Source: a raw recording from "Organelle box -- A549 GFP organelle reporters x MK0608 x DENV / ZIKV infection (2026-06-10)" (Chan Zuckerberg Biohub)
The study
Live human lung adenocarcinoma cells (A549), carrying a GFP organelle marker and an mCherry virus reporter, are imaged with or without dengue or Zika virus, and with MK-0608 (blocks viral genome replication) or its solvent DMSO.

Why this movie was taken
It is an uninfected, DMSO (vehicle) control, to compare with the other SEC61B wells: uninfected with 30 µM MK-0608, and dengue-infected with DMSO or MK-0608. Top left: GFP-SEC61B (endoplasmic reticulum), a maximum projection that may not span the cells' whole depth. Top right: label-free phase, one plane. Bottom left: mCherry pAL40, a dengue infection sensor; from general knowledge, such sensors are anchored in the endoplasmic reticulum and move to the nucleus when the viral protease cuts them. Bottom right: merge, GFP green, mCherry magenta. Spinning-disk confocal, 0.352 µm per pixel. Only 4 frames, at 0, 6, 12 and 18 h after the first, so cells can move, divide or detach unseen. Contrast is fixed, gamma 0.7; bright parts can saturate. Bleaching, drift and focus are uncorrected. Fields of one well may overlap and are not independent replicates.

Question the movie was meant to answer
Without virus or drug, how do the cells, their endoplasmic reticulum marker and the sensor's brightness and location look over 18 h, and does anything change?

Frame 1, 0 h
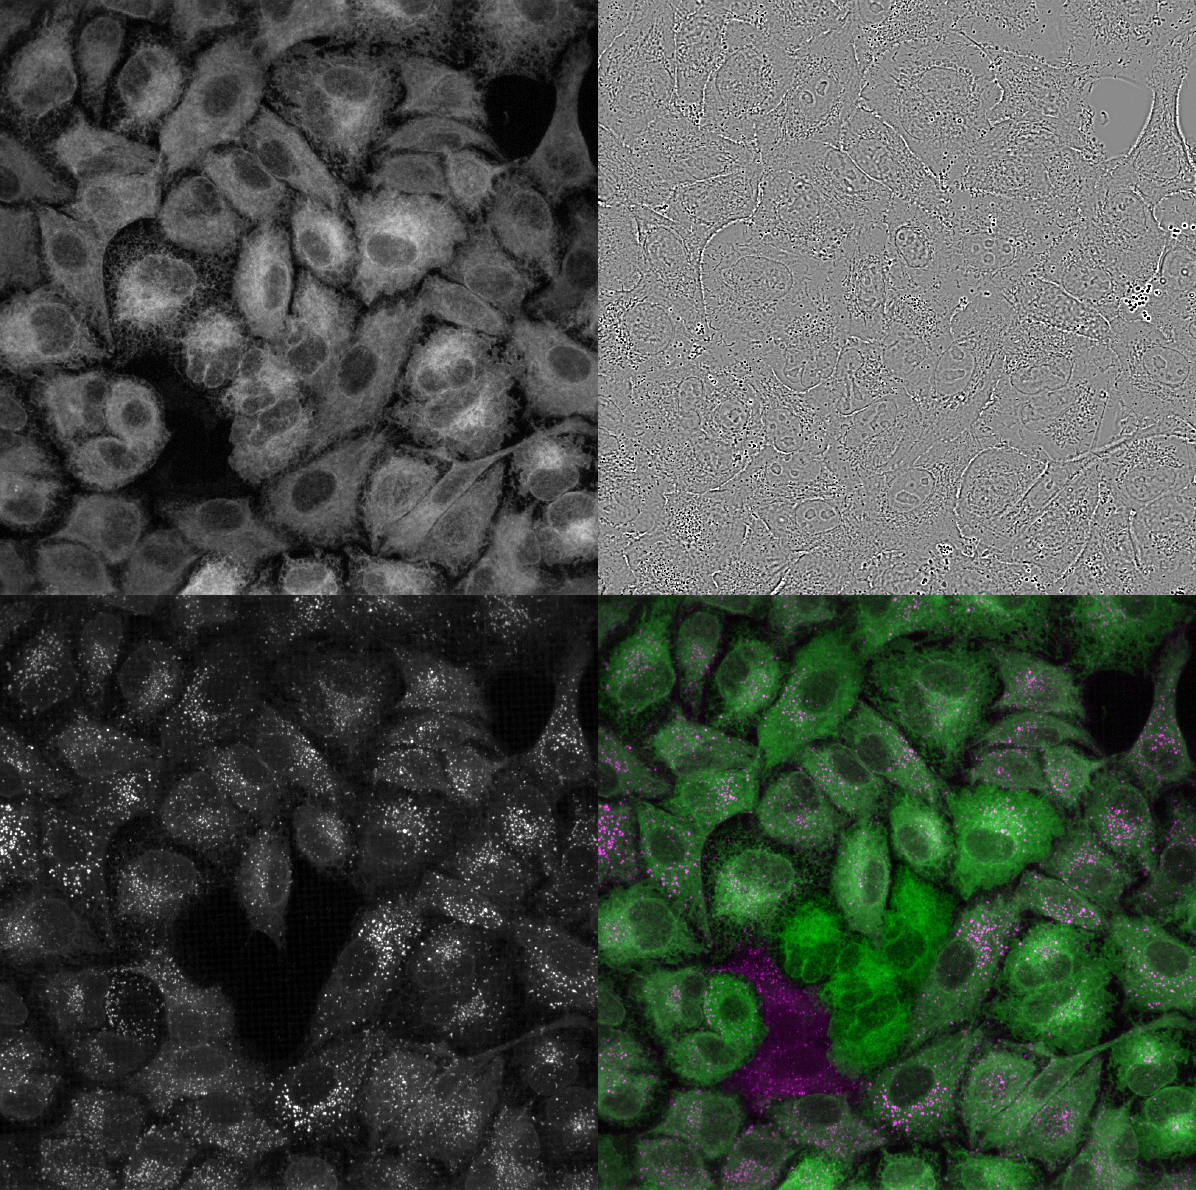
These A549 cells form a nearly confluent epithelial sheet, and GFP-SEC61B, a subunit of the channel that passes new proteins into the endoplasmic reticulum (ER), outlines that organelle. The ER is continuous with the nuclear envelope, so the marker rims dark nuclei, is densest beside them and thins into a lacy network in flat cell margins. Dengue replicates on ER membranes, and its protease would cut the pAL40 sensor, freeing mCherry to enter nuclei; a similar ER-anchored reporter did so in infected cells but not in uninfected ones [PMC9640912]. With neither virus nor drug, this well tests how stable the ER and the intact sensor are on their own.

At the start, the cells are spread and attached, with one bare gap inside the field and a second cut off by its edge, the two separated by a single narrow cell. The sensor gives a dim haze that is typically about a fifth weaker over nuclei than around them and fills none, as expected if it is uncut. It also gathers in bright puncta, often near the nucleus; these are probably lysosomes, where mCherry resists degradation, though aggregates are possible.

Expression is mixed: a central cluster carries SEC61B but almost no sensor, while a patch beside it carries sensor with almost no SEC61B and holds two nuclei side by side, so neither dark patch is a hole in the sheet. Several cells, including some in that cluster, have lobed or multiple nuclei, suggesting earlier faulty divisions. Since no virus is present, neither trait can be blamed on infection.

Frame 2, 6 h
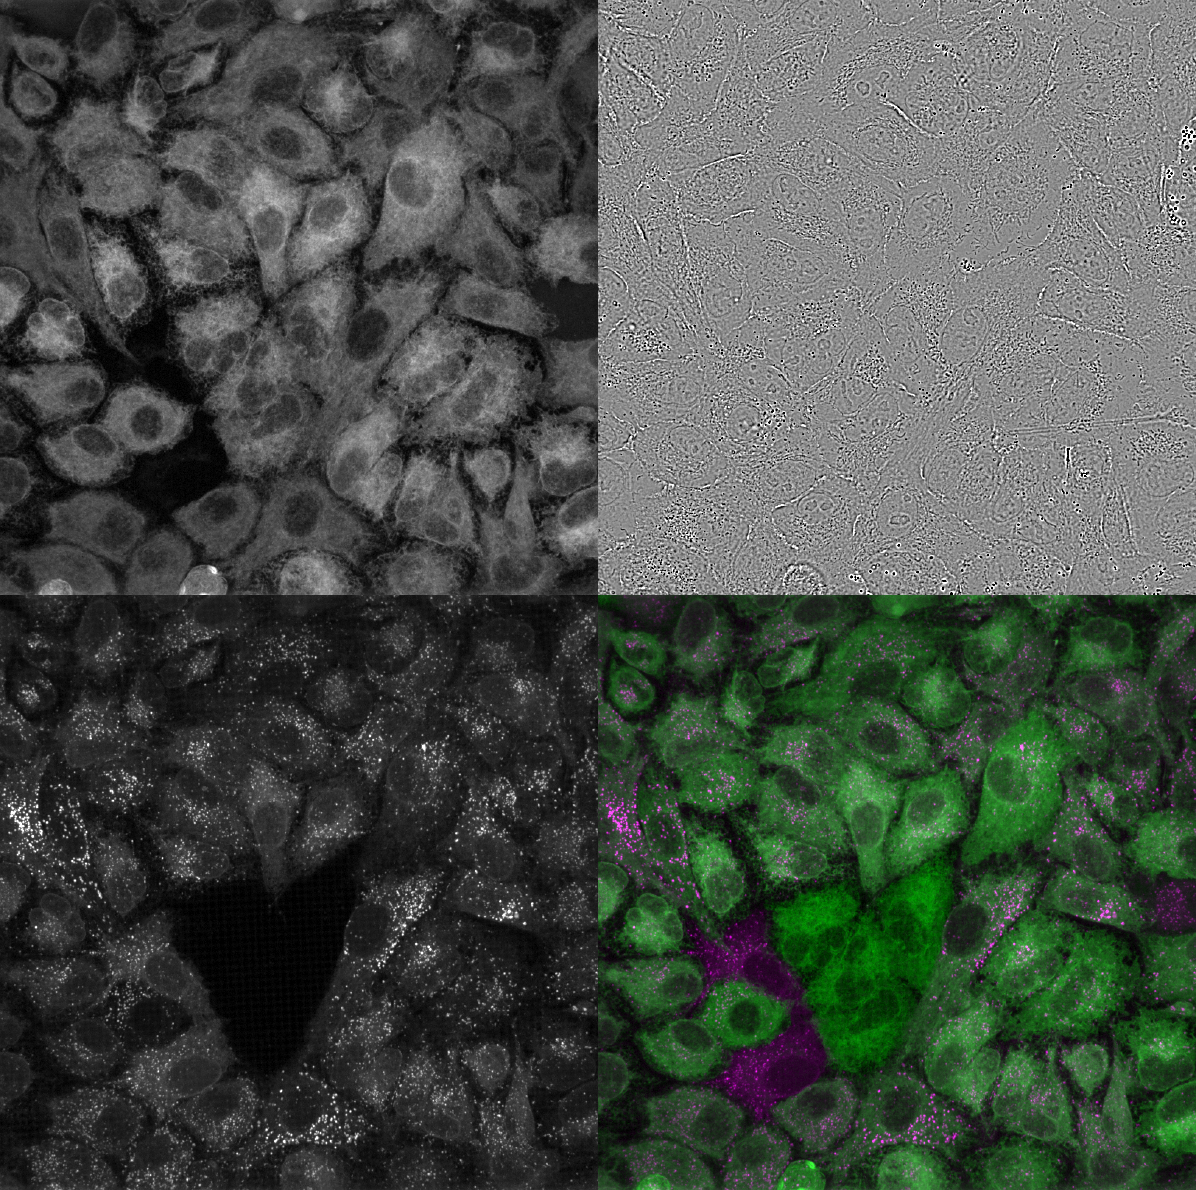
The sheet has rearranged and closed both bare gaps: flat cytoplasm now covers them in phase and in both markers. Six hours is enough for neighbours to crawl and spread into free space, and A549 cells migrate readily, though division could also have helped and would have gone unseen.

The sensor-poor cluster has spread into a fuller wedge, covering about 2,600 µm² against 2,000 µm² at 0 h, as the sensor-carrying cell that notched its top has largely drawn back. Its lobed, crowded nuclei persist, so this is a lasting trait of these cells. Beside it, a SEC61B-positive cell with only weak sensor haze and some puncta now lies between two sensor-only cells. The two nuclei of that patch, side by side at 0 h, are thus parted, so neighbours can wedge between one another within hours.

The ER keeps its bright perinuclear region and lacy edges, and the sensor still fills no nuclei while its puncta persist. This fits an uncut sensor and an ER remodelled mainly along with cell shape. A rounded cell with bright SEC61B at the lower edge shows no nucleus outlined by ER, so it could be dividing, but dying is also possible; one frame cannot say.

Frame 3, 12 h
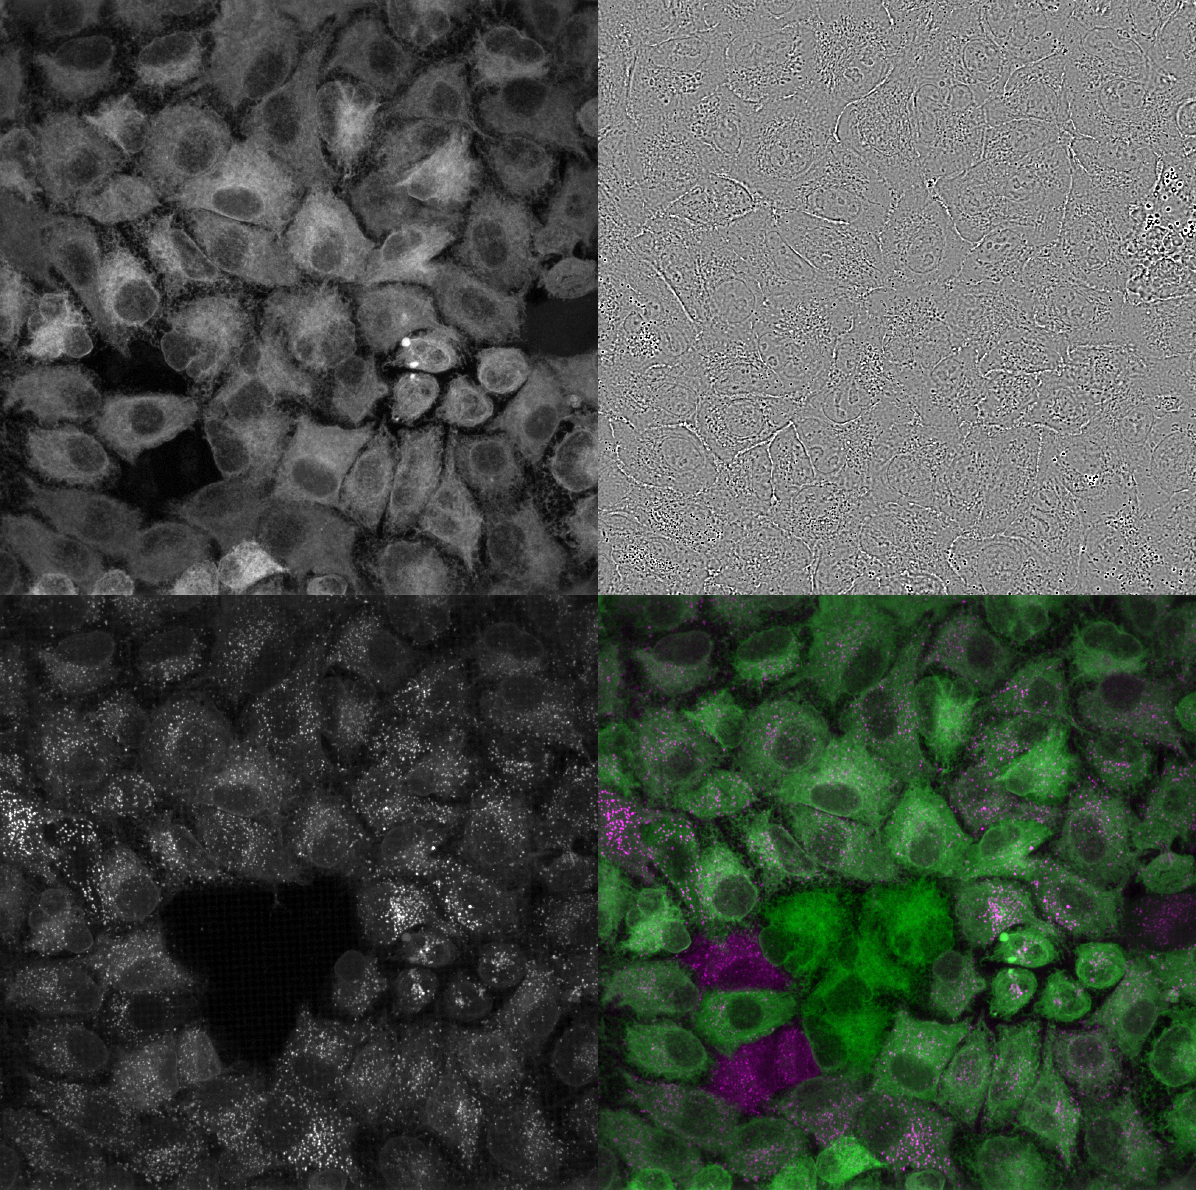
The sheet has probably gained cells by division, in three places. Beside the sensor-poor cluster, where two large cells with lacy ER lay at 6 h, four small, compact cells now sit together, each with its own nuclear region. At the lower edge, two adjoining SEC61B-bright cells occupy the place of the cell that had rounded at 6 h, which favours mitosis over death there. One of the two sensor-only cells has become two abutting cells with a border between them in phase, so daughters apparently keep the parent's lack of SEC61B. No mitosis was caught, so shrinkage or arrival of neighbours remains possible.

The compact cells' SEC61B looks bright partly because the ER is packed into thicker, smaller cells. Some carry very bright SEC61B blobs up to about 2.4 µm across, like the rounded cell at 6 h. The sensor is also raised in them, more than two-fold over the adjacent cytoplasm, so they are not a build-up of SEC61B alone; they may be condensed or stacked ER, not necessarily damage.

The sensor-poor cluster keeps its size, and a small sensor-carrying cell now indents its flank, so neighbours are still exchanging positions. Refractile beads have lain at the right margin since 0 h; the larger vesicle-filled mass there now could be a dying cell or settled debris.

Elsewhere the ER keeps its perinuclear and lacy pattern. The sensor keeps its puncta and shows no clear nuclear accumulation, even in the compact cells, so division and crowding have not mimicked cleavage.

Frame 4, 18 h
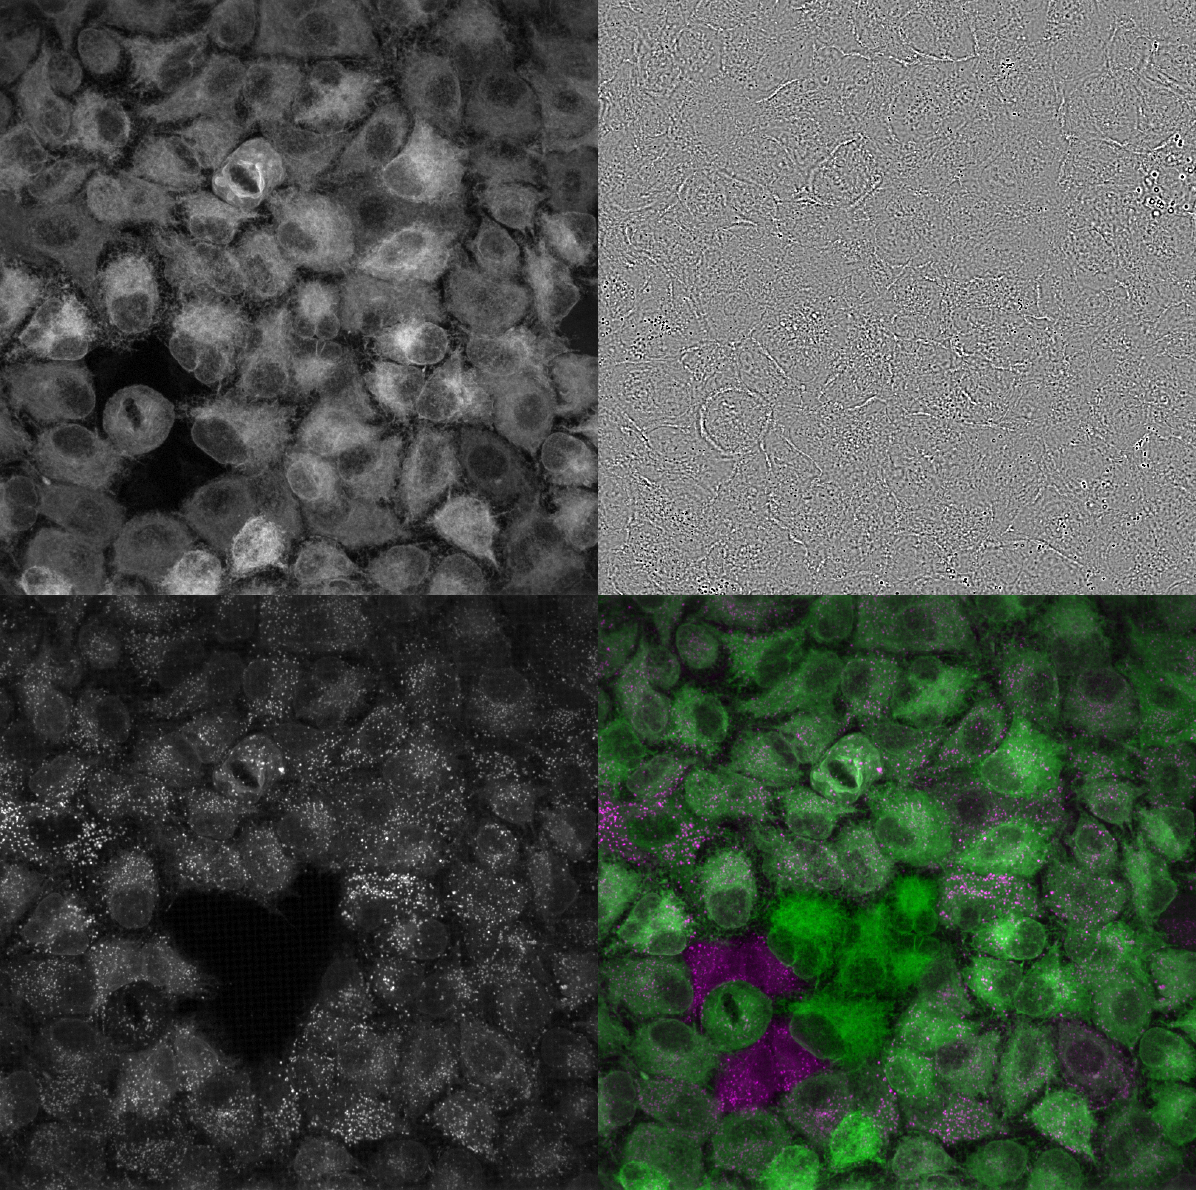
The untreated cells are still proliferating: two have rounded into mitosis, each with a dark bar where condensed chromosomes, probably lined up near metaphase, exclude the ER. One is the SEC61B-positive cell between the sensor-only cells; it had an oval interphase nucleus at 12 h, so it entered mitosis within this interval. In the other, bright ER sheets press close around the chromosomes. Metaphase spindles usually sit in a wider zone free of ER [PMC9066052], so its exact stage is uncertain, and projection may lay ER over the spindle. By a count from SEC61B and sensor outlines, the field now holds about 90 cells against about 64 at 0 h; division must share credit with cells moving in.

The four compact cells are larger again: SEC61B-bright cells with lacy edges occupy their place and the very bright round blobs are gone, though one still has a dense mass of ER beside its nucleus. This supports recently divided daughters respreading and argues against lasting damage. In the sensor-poor cluster, a large cell with a lobed nucleus has given way to two small cells with lobed nuclei, facing each other like daughters, probably an imperfect division.

The sensor is excluded from the chromosomes in both mitotic cells, and in the brighter one it follows the ER sheets around them, as an ER-anchored protein should. Interphase nuclei show no clear accumulation. The brightest sensor puncta are now scarcer while the haze is slightly stronger. Over 18 h, SEC61B changes with cell shape and division, while the sensor keeps its uncut location.

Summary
These untreated A549 cells form a living, shifting epithelial sheet whose ER follows cell shape and the cell cycle. SEC61B rims the nuclei, is dense beside them and thins into lace at flat margins in every frame. At 0 h the sheet had two bare gaps, one cut by the field edge, and by 6 h cells covered both, probably by crawling and spreading. At 12 h four small cells with dense ER sat where two large ones had been, a rounded cell's place held two bright cells, and one sensor-only cell had become two, which suggests several unseen divisions. By 18 h the compact cells had respread, and two rounded cells showed metaphase-like bars from which ER and sensor were excluded. The field held about 90 cells against 64 at 0 h, from division and perhaps cells moving in. Neighbours exchanged positions throughout, but the sensor-poor cluster stayed together. The sensor remained a haze with puncta and never filled nuclei, as expected if no viral protease cuts it. A vesicle-filled mass at the right margin at 12 h may be a dying cell, but widespread death was not seen.

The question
The movie answers most of this. The cells stay attached, move and divide. ER architecture is stable apart from rounding and compaction, and mean SEC61B signal changed little (about 6% higher at 18 h than at 0 h). Sensor location is stable: haze over nuclei was typically 0.8 to 0.9 of that around them at 0 and 18 h, whereas in a dengue-infected field with DMSO the sensor filled most nuclei by 12 h, more than tenfold above their surroundings. Sensor brightness shifts mildly: haze rose about 15%, while the share of bright puncta fell from 19% to 10%. The same loss of bright puncta occurs in three other fields of this well and in an uninfected MK-0608 field, so it is not peculiar to these cells; bleaching, focus, thickness or real turnover could cause it. Four frames miss short events, and one well cannot show what drug or virus does.

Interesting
1. *Reporter expression is patchy and appears heritable.* A cohesive SEC61B-positive cluster lacks visible sensor, while adjacent cells carry sensor with almost no SEC61B, in all frames; another field of the well also has both kinds. The apparent daughters of a sensor-only cell at 12 h also lack SEC61B. These may be clones that silenced or never received one construct. The pattern is certain, the cause a guess. Lineage tracking, sorting and transgene sequencing would test it. Sensor-poor cells could also be miscounted as uninfected.

2. *Lobed nuclei persist in that cluster.* By 18 h two small cells with lobed nuclei replaced a large one, so faulty division may recur and be inherited. Confidence is moderate for persistence and low for mechanism. Histone-labelled imaging every few minutes, with karyotyping, would test it.

3. *Very bright SEC61B blobs are transient and also contain sensor signal.* They appear in a rounded cell at 6 h, which probably divided, and in compact cells at 12 h, and are gone from the latter's place by 18 h. Sensor is raised in them too, which favours stacked ER around division or mixed aggregates over clumping of SEC61B alone; stressed ER and autofluorescence remain possible. Confidence in the cause is low. Faster imaging, electron microscopy and untagged ER markers would separate these.

